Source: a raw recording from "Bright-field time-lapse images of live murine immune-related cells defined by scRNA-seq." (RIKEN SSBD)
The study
The depositors filmed single live mouse cells, then isolated each with an automated cell picker and assigned its type by single-cell RNA sequencing. One set covers three cell lines (T cell, leukemia, hematopoietic progenitor), apparently imaged as a mixture (inferred from the file name); the other covers primary blood CD4+ T, CD8+ T and B cells.

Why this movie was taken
It is one of many recordings in a collection linking label-free images of individual cells to their sequenced type; it was not chosen for any event and may be uneventful. This cell was assigned to the T cell line. Greyscale bright field, inverted microscope (Nikon Ti2-E), 20x objective, one focal plane; no reporter, and brightness is optical contrast that depends on focus. 30 frames, 1 min apart, 0 to 29 min. The field is a 32 x 32 µm crop, enlarged 4x (0.08 µm per pixel as shown; original 0.32 µm), so fine detail is interpolated. Contrast is fixed; no frames were dropped or averaged. The crop appears re-centred on the cell in each frame, so travel cannot be read. No treatment or control is recorded; medium, temperature and substrate are unknown.

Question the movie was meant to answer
What do the outline, size and internal texture of this cell look like in bright field, and do they change over 29 min?

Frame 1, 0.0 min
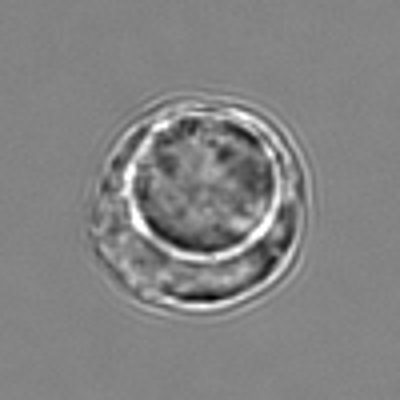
This is a single cell of a mouse T cell line, filmed live without label and later typed by RNA sequencing. Lymphoid line cells typically have a large nucleus, a modest rim of cytoplasm holding mitochondria and vesicles, and an actin cortex under the plasma membrane. Cortical tension keeps an unpolarised cell round, while actin protrusion and myosin contraction can reshape it within minutes. Here those parts show only through differences in refractive index, and the series asks whether outline, size and texture hold steady for 29 min.

The cell is now rounded and unpolarised: its outline is nearly circular, about 17 µm across, with slight flattening and small irregularities but no leading edge or tail. Inside sits an off-centre, mottled sphere about 12 µm wide, leaving a thick crescent of granular cytoplasm on one side and a thin rim opposite. The sphere could be the nucleus, and its size would suit a lymphoblast. Its boundary is unusually sharp, however, and runs bright outside and dark inside like the cell's own edge, as expected of a body denser than its surroundings if both edges lie on the same side of focus. A watery vacuole fits that less well, and nucleoplasm in two human cell lines is less dense than cytoplasm (PMC7732746). An enclosed cell, or a dense nucleus in a swollen, dying cell, therefore remains possible. One frame cannot establish viability. Later movement of the granules, sphere or membrane would help separate these readings.

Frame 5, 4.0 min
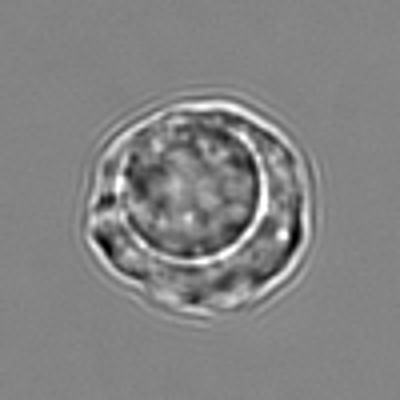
The cell is reworking its surface without polarising. Shallow bulges and flattened stretches shift around its edge from minute to minute, leaving it more angular and scalloped by 4 min, while overall width stays near 17 µm. This probably reflects local changes in actomyosin tension and membrane attachment, with cytoplasm pushing out where the cortex is weaker. No protrusion persists as a leading edge, and the cell shows neither net swelling nor shrinkage.

The inner sphere keeps its round form and roughly 12 µm width but shifts about 1 µm within the cell between 2 and 4 min, widening the cytoplasm on one flank so that the crescent's bulk swings some 35° around it. That suits a stiff or tense body, possibly the nucleus, carried by cytoplasmic movement or by rolling of the whole cell. Granules also rearrange around it. Its mottling changes every minute, perhaps because organelles pass above or below it, the sphere rotates, or focus shifts. Together this favours a mechanically active cell, but does not prove viability or identify the sphere.

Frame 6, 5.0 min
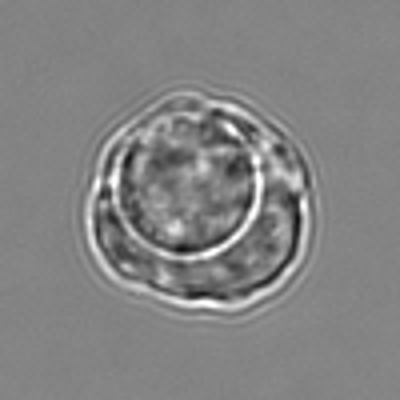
The cell keeps remodelling its cortex. Within this minute it pushes out a low, rounded bulge, roughly 1 µm high, over the side where the inner sphere lies closest to the membrane, while the angular, notched flank smooths and the edge around the thick cytoplasm forms shallow lobes. The bulge has few visible granules, which would suit a small bleb: fluid cytoplasm pressed out where the cortex is weak or detached, before organelles or new actin fill it. A broad actin-driven ruffle or rotation of an uneven cell could look similar. Its retraction, if seen, would favour blebbing.

The sphere stays round and about 12 µm wide, shifting less than 0.5 µm, so it is not visibly deformed by the changing outline. Granules in the crescent have rearranged, as has the mottling over the sphere, though focus may contribute. With overall cell width steady at about 17 µm, this is local reshaping, without clear swelling or polarisation.

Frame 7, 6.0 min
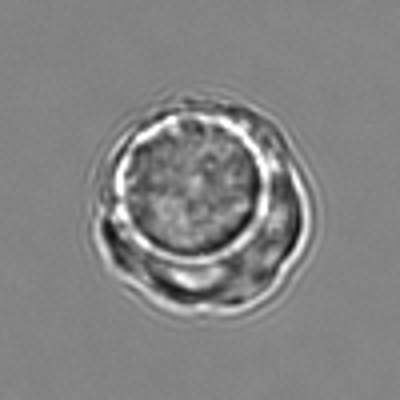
The cell takes back the low bulge it pushed out a minute ago: the rim over the sphere thins by about 0.5-1 µm and now follows the sphere's curve. Loss within a minute supports a small bleb, pulled in as actin and myosin rebuild the cortex beneath its membrane, though rotation or a focus shift, suggested by the fainter edge there, could contribute. The thick cytoplasm stays lobed, with shallow notches between the lobes, so cortical tension is probably still uneven.

The sphere remains round and about 12 µm wide, and its boundary can now be followed almost all the way round. This supports a closed, stiff or tense body, but does not separate nucleus from vacuole or engulfed cell. Its sharper edge and finer mottling may mean only that it sits differently in focus. A lens-shaped refractile patch, 4-5 µm wide, appears in the crescent beside it, perhaps a vesicle, a surface fold or an out-of-plane lobe; persistence would favour an organelle.

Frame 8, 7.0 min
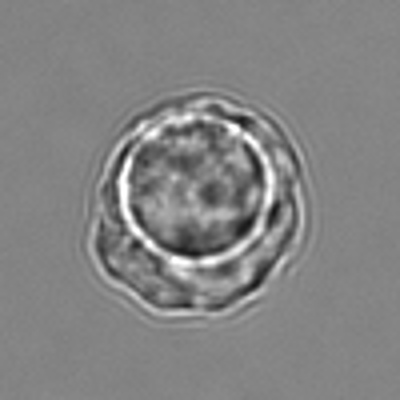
The cell keeps shifting its uneven cortical tension. Around the thick cytoplasm, the rounded lobes and notches give way to straighter facets meeting at blunt corners, while one flank bulges outward and the opposite one draws in. The crescent's bulk thereby swings about 25° around the sphere within the minute, undoing most of its earlier swing the other way. This suits cortical actomyosin pulling some stretches taut as cytoplasm moves along the crescent, although rolling could contribute. Overall width stays near 17 µm, and no front or tail forms.

The lens-shaped refractile patch has broken up into diffuse texture. Its loss within a minute weakens the stable-organelle reading and favours a transient fold, an out-of-plane lobe or rearranged contents. The rim over the sphere is again clearly outlined and slightly thicker, so the apparent bleb retraction at 6 min may have been partly a focus effect, or the cortex there has pushed out again.

The sphere remains round and about 12 µm wide. A darker spot, roughly 2 µm across, now stands out within its mottling; it could be a nucleolus or an overlying organelle, and only persistence would help tell.

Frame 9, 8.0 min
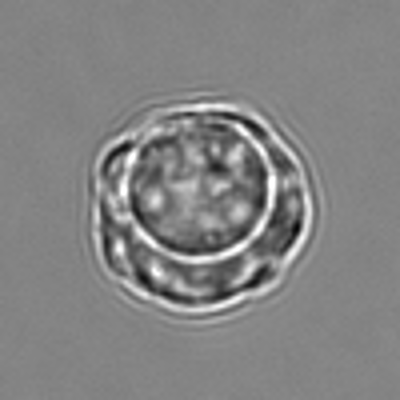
The cell redistributes its peripheral cytoplasm while staying unpolarised. The straight facets and blunt corners of a minute ago round off into shallow lobes. A new shoulder bulges beside the sphere on one flank, the opposite flank swells slightly, and the rim over the sphere thins by about 0.5 µm. The crescent's deepest part keeps its thickness. Cortical actomyosin is probably relaxing along some stretches and tightening along others, squeezing cytoplasm sideways around the sphere, though rolling could give a similar change. Width remains near 17 µm, so these facets were short-lived tension patterns, not the start of a front or tail.

The sphere stays round, about 12 µm wide, as the cytoplasm around it shifts. The 2 µm dark spot has not stayed in place; a smaller one lies about 2 µm away among new bright specks. That weakens the fixed-nucleolus reading and suits overlying organelles moving or the sphere rotating, but sharper edges suggest a focus shift that could also change the mottling.

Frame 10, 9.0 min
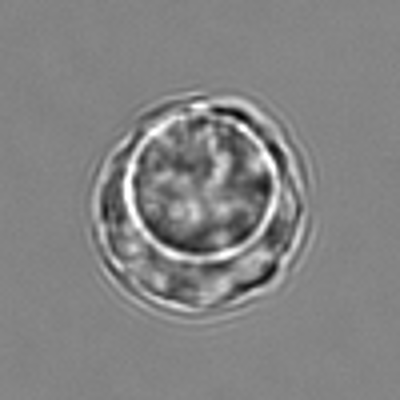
The cell relaxes one side of its cortex while keeping tension on the other. The shoulder beside the sphere and the neighbouring lobes around the thick cytoplasm merge into one smooth arc, whereas the opposite flank keeps its notch and sharpens into a blunt corner. A small, low lobe also stands out over the sphere, next to a pinch where the membrane almost meets it. Probably actomyosin has evened out along the smoothed stretch while local contraction or attachment persists elsewhere. The retained notch, and two bright granules that stay roughly in place in the crescent, argue against large in-plane rolling as the main cause. Fainter, doubled edges suggest a focus change that may exaggerate the smoothing.

The sphere stays round and about 12 µm wide, with its boundary again nearly complete. Its mottling is rearranged, and the small dark spot seen at 8 min cannot be traced, so the pattern still identifies no fixed nucleolus. Width remains near 17 µm, with no polarity or clear volume change.

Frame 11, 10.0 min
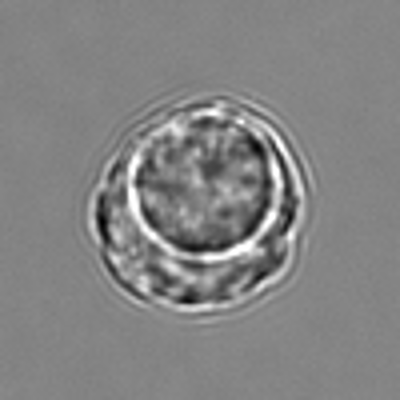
The cell reverses last minute's pattern of cortical tension. The smooth arc beside the thick cytoplasm breaks into a rounded shoulder with shallow notches and a flattened stretch above it, while the scalloped edge on the opposite side of the sphere evens into one taut curve, absorbing the low lobe seen at 9 min. Between the flattened stretch and the flank facing it, the cell's narrowest diameter falls by about 0.7 µm. Farther along that facing flank, the blunt corner rounds and a notch now lies about 2 µm nearer the sphere. Actomyosin is probably loosening in some stretches and tightening in others, moving cytoplasm sideways; slight rolling could contribute. The smoothing at 9 min was therefore transient, not lasting relaxation.

The sphere stays about 12 µm wide and its crescent keeps its depth, so the reshaping is superficial. Its boundary fades near the thin rim, perhaps from focus or overlying cytoplasm, not necessarily rupture. Its mottling becomes finer, with a new dark patch whose identity is unclear, and the two bright granules can no longer be followed confidently. Width across the other diameters remains near 17 µm or a little more, without polarity.

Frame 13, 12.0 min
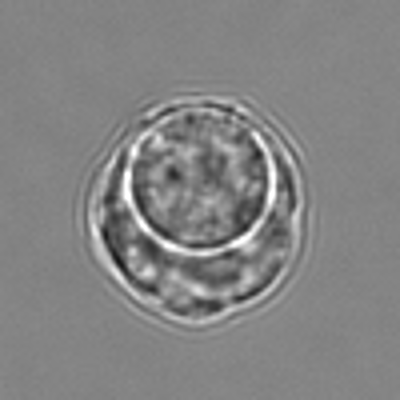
The cell pushes cytoplasm toward the pole opposite the thin rim, its first reshaping here to build over two successive minutes. The crescent deepens from about 4 to 5 and then 5.5 µm, lengthening the cell along that axis to roughly 18 µm while its width stays near 17 µm. The pole comes to a blunt point at 11 min, then fills out by 12 min into a rounded lobe flanked by shallow notches. Probably cortical actomyosin tightens on both flanks and squeezes cytoplasm into a weaker stretch between them. The pointed start, slow growth and granular contents fit a small clear bleb less well, and tilting of an uneven cell could also lengthen the profile. One lobe is not yet polarity; persistence would strengthen that reading.

The flank beside the crescent that was notched at 10 min smooths into an arc. The sphere stays round and about 12 µm wide, so the reshaping does not visibly deform it. A new 1 µm dark spot over it, absent at 11 min, still identifies no fixed nucleolus.

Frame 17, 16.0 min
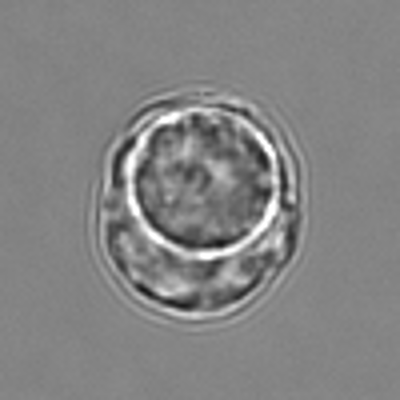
The cell withdraws the cytoplasmic lobe instead of developing it into a leading edge or tail. The lobe reaches about 6 µm beyond the sphere at 13 min, ragged and shifted to one side, then flattens to about 5 µm within the next minute and stays low. Its slow growth and faster loss suggest that contracting cortex pushed the cytoplasm back, though tilting could contribute. This weakens the polarity reading at 12 min.

The cell then draws in its flanks, narrowing by roughly 1 µm, from about 17 to 16 µm, by 15-16 min. Shallow pinches form beside the sphere, between a lobed cap and a smoother crescent. Cortical tension is probably rising there; the cell may be thickening out of plane, so the narrower profile need not mean volume loss.

The sphere stays round and about 12 µm wide, suggesting a stiff or tense body. Little of its mottling persists from minute to minute. Chromatin is usually too constrained for that, so moving organelles above or below a nucleus, sphere rotation, focus changes or particles in an enclosed body are likelier sources.

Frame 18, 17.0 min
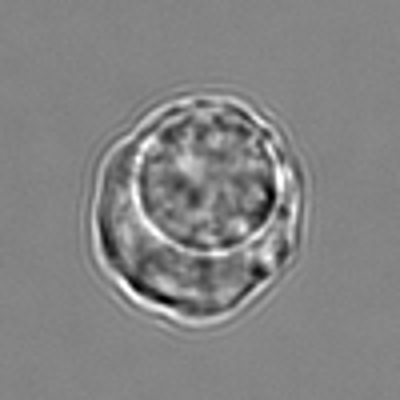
The cell releases the squeeze on its flanks. It widens by roughly 0.5-1 µm within a minute, almost entirely on one side, where the pinch beside the sphere fills out and cytoplasm there thickens from about 2 to 3 µm. A shallow notch now sits nearer the thin-rim cap. The thick-cytoplasm pole also bulges by roughly 0.5 µm, while the edge leading to it on the opposite flank flattens. Cortical actomyosin has probably relaxed along the bulging flank and kept tension elsewhere, letting cytoplasm flow back around the sphere. Rolling could contribute, and a focus change may exaggerate the sharper outline, but would not readily explain a one-sided bulge. The narrowing at 15-16 min therefore looks like a passing contraction rather than lasting shrinkage.

The sphere stays round and about 12 µm wide. Its fainter boundary probably reflects focus, so it does not show dissolution. A dark granule about 1 µm across appears in the crescent near the flattened edge, identity unknown.

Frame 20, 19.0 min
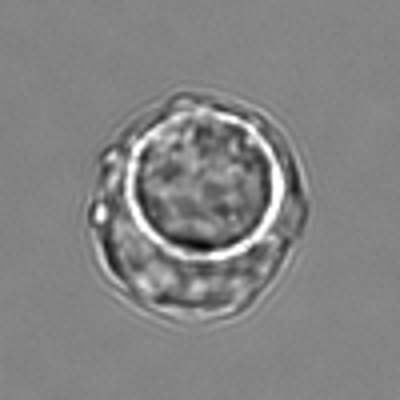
The cell finishes releasing its flank squeeze, then breaks its surface into smaller protrusions. By 18 min the notch near the thin-rim cap has filled and width is back near 17 µm, supporting a passing contraction at 15-16 min. By 19 min a low bump about 2 µm across rises over the sphere, one flank becomes beaded with a bright body about 1 µm across at its edge, and the opposite flank bears a pale, pointed lobe. These could be small blebs, ruffles or folds forming where the cortex is locally weak or actin is pushing, with a vesicle or attached particle possible at the bright spot. No protrusion dominates, so the cell remains unpolarised.

The sphere stays round, and its closed boundary is now much stronger. The accompanying fading of the cell edge points to a focus or height change, so the thicker ring does not show real swelling. It confirms a sharp refractive boundary, still bright outside and dark inside like the cell's own edge, which suits a dense nucleus or an enclosed cell better than a watery vacuole. The dark granule seen at 17 min is no longer distinct.

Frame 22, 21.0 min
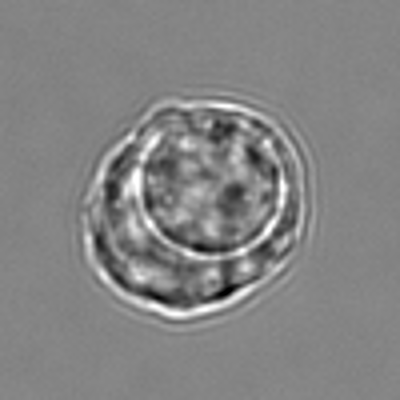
The cell reabsorbs its small protrusions and gathers cytoplasm on one flank. By 20 min the beaded edge and its bright body are gone and the pale, pointed lobe is rounded. This favours short-lived blebs, ruffles or folds, though a focus change could hide a particle.

By 21 min the cytoplasm beside the sphere on the formerly beaded flank has deepened from about 3 to 4.5 µm, while the opposite rim has thinned slightly. Two roughly facing stretches, one beside the crescent and one across the cell, have straightened, leaving a blunt corner at the crescent's pole and the cell mildly oblong. Actomyosin is probably taut along the straight stretches, squeezing cytoplasm sideways; rolling could contribute. This is not yet polarity.

The sphere stays round and about 12 µm wide. Its ring thins and fades beside the cap as the cell edge sharpens, reversing the focus-like change at 19 min. Even so, much of its mottling carries over from 20 to 21 min, the clearest persistence so far, including a dark patch about 2 µm across that is diffuse at first and then sharper in nearly the same place. The sphere and whatever lies over it therefore turned little in that minute, though two frames cannot establish a nucleolus.

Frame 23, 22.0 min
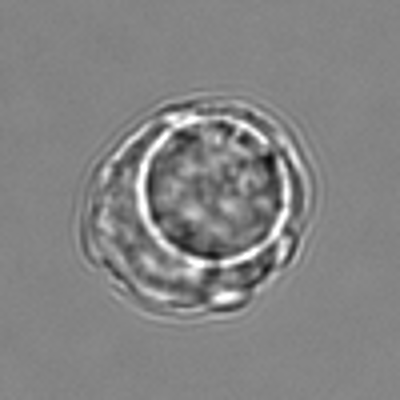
The cell breaks up its taut, straight facet into small surface lobes. Along the crescent, the blunt corner at the pole is lost and two bright bodies, about 2-3 and 1-2 µm long, now sit at either end of the formerly straight stretch, with shallow notches beside them. These are probably blebs, folds or ruffles forming where cortical tension has become uneven again. As at 19 min, they appear while the cell edge fades and doubles and the sphere's ring strengthens, so they may partly be out-of-plane lobes revealed by a focus or height change. The mild elongation seen at 21 min has not developed into polarity.

The sphere stays round and about 12 µm wide. The cytoplasm between it and the former corner thins from nearly 5 to under 4 µm, but the crescent keeps a depth of about 5 µm farther round the opposite flank, and a clear gap opens at the cap. The thick cytoplasm is therefore being redistributed around the sphere, by flow or by rolling of the cell, rather than lost. The dark 2 µm patch has gone, weakening the nucleolus reading.

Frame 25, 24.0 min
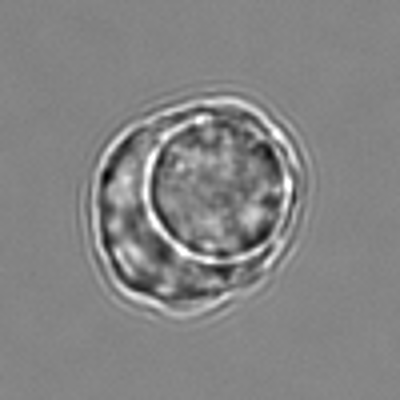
The cell takes back the two bright surface bodies, then pushes out a clearer lobe near the crescent's pole. Both bodies are gone by 23 min, while the sphere's ring is still strong and the cell edge still faint, so focus alone explains their loss poorly; short-lived blebs or folds fit better. The flank between them is left nearly straight, probably a stretch of taut cortex. Cytoplasm is thin on both flanks, leaving the cell only about 14.5-15 µm across at the sphere by 24 min and mildly oblong, as in the earlier flank squeeze.

By 24 min a lobe about 5-6 µm wide and 1 µm high stands beside that flank. It is nearly free of granules, with granular cytoplasm stopping at its base, which suits a small bleb filled with fluid cytoplasm; an out-of-plane fold remains possible.

The sphere stays round and near 12 µm wide, but the gap at the cap closes again, reversing its shift at 22 min. Its ring thins as the cell edge sharpens, probably from focus. A dark spot about 1 µm across beside the sphere at 23 min does not stay in place. The cell remains unpolarised.

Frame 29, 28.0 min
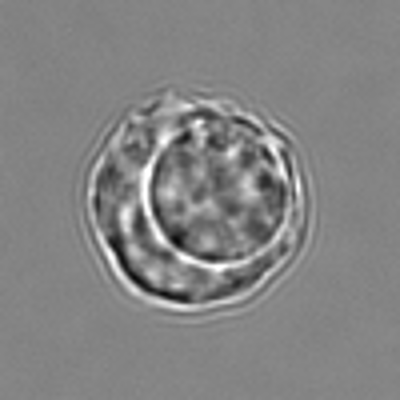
The cell relaxes its flanks, squeezes them again and lets go within two minutes. By 25 min the clear lobe no longer stands out and the outline is rounder and wider across the sphere, which supports a short-lived bleb. By 26 min the cell pinches in on both flanks beside the sphere, narrowing across them by 1-2 µm, back to the roughly 15 µm of 24 min, and leaving a lobed crescent. This resembles the 15-16 min pattern, probably actomyosin contraction pressing cytoplasm around the sphere, though tilting could contribute.

At 27 min the notches begin filling and a small point, about 1 µm high, appears at the crescent and is gone by 28 min. One pinched flank then swells into a pale, ragged lobe with a fine tip, perhaps a ruffle or bleb where the cortex has loosened. Near the crescent's pole, one smooth, dark-lined stretch lasts from 25 to 28 min, probably steadier cortex.

The sphere stays round and about 12 µm wide through the squeeze, again suggesting a stiff or tense body. Its changing mottling still does not identify it, and no front or tail develops.

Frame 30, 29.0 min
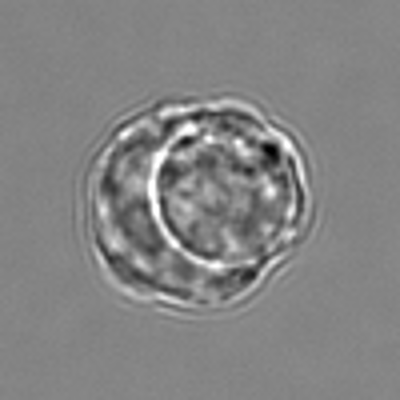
The cell takes back its ragged lobe and shifts its cortical tension once more. The pale lobe and fine tip are gone within a minute, favouring a short-lived ruffle or bleb, and two low, smooth swells now cover that side of the sphere. The opposite flank pinches inward beside the sphere, where cytoplasm thins almost to nothing. The smooth stretch near the crescent's pole breaks into shallow lobes, so its steadier cortex was also temporary. Local actomyosin contraction and release probably drive this, though rolling could contribute.

The sphere remains round and close to 12 µm wide, but part of its boundary is lost beneath a new row of bright specks and a dark patch about 1.5 µm across, perhaps overlying organelles or a focus effect.

Over 29 min, outline and texture change almost every minute, yet width returns to about 17 µm without lasting polarity, swelling or shrinkage. The lasting change is in layout: the thick cytoplasm has moved about 60° around the sphere since 16 min. The reversible reshaping suits an active cell; the sphere could be a dense nucleus or an enclosed body, and neither its identity nor the cell's viability is proven.

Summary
This T-line cell reshapes its surface continually around a round inner body, returning toward its starting size. Its actin cortex probably acts as an uneven, contractile shell: taut stretches flatten or pinch, weaker stretches bulge, and cytoplasm shifts between them. Bulges and facets came and went within minutes from the start. A granular lobe built up at the thick-cytoplasm pole from 11 to 13 min, then was withdrawn by 14 min. The flanks squeezed at 15-16 min, narrowing the cell by about 1 µm, and recovered by 18 min. Small protrusions appeared at 19, 22, 24 and 28 min and were soon lost. The cell was narrow across the sphere again at 23-24 and 26 min, with a brief release between. By 29 min width was again near 17 µm, and no front or tail had lasted. From 16 min the thick cytoplasm also moved steadily around the inner body. That body stayed round and about 12 µm wide while its mottling kept changing; it could be a dense nucleus or an enclosed cell. Rolling and focus drift may explain part of this.

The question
The movie answers this partly. The outline is rounded, lobed or faceted, and changes every minute: smooth at 0 min, angular at 7, lobed at the pole at 12, oblong at 21 and scalloped at 29. Size is steady: projected area stays within about 6% of its mean, and the brief narrowings do not last, but one focal plane cannot give volume. Internal texture is a mottled, sharply bounded sphere within a granular crescent of cytoplasm. The fine pattern seldom survives a minute, with a clear exception from 20 to 21 min, and focus contributes. This sphere is not a general T-line feature: three other cells of the line in the collection show no such closed boundary. The frames cannot identify the sphere, prove viability or show which features distinguish T-line cells.

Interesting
1. The thick cytoplasm changes position around the sphere. It swings about 35° one way from 2 to 4 min and is back by 9 min, then moves about 60° the other way from 16 to 29 min, passing 120° of its course's starting axis no more than briefly in reverse. The sphere may be moving relative to the cytoplasm, or the whole cell may be rolling. The shift is clear; its cause is not. Labelled nucleus, centrosome and membrane, imaged in 3D, would separate these.

2. The cell narrows repeatedly, at 10-11, 15-16, 23-24 and 26 min, without visibly deforming the sphere. This could be recurrent actomyosin contraction around a stiff or tense body; in rounded, suspended fibroblasts, myosin II forces do deform the cell, though measured over seconds (PMC4275901). Confidence is moderate for the narrowing and low for the mechanism, and the spacing is irregular, so no rhythm is shown. Longer 3D movies with a myosin reporter, with and without myosin inhibition, would test it.

3. The sphere's edge is bright outside and dark inside throughout, like the cell's own edge, as expected of a body denser than its surroundings if both are on the same side of focus. That fits a watery vacuole poorly, and nucleoplasm was less dense than cytoplasm in two human lines (PMC7732746). A condensed nucleus in dilute cytoplasm or an enclosed cell are possible; confidence in either is low. The fast-changing mottling does not decide, since the interiors of other cells in the collection change as quickly. DNA, nuclear-envelope, mitochondrial and viability dyes with focal stacks would.

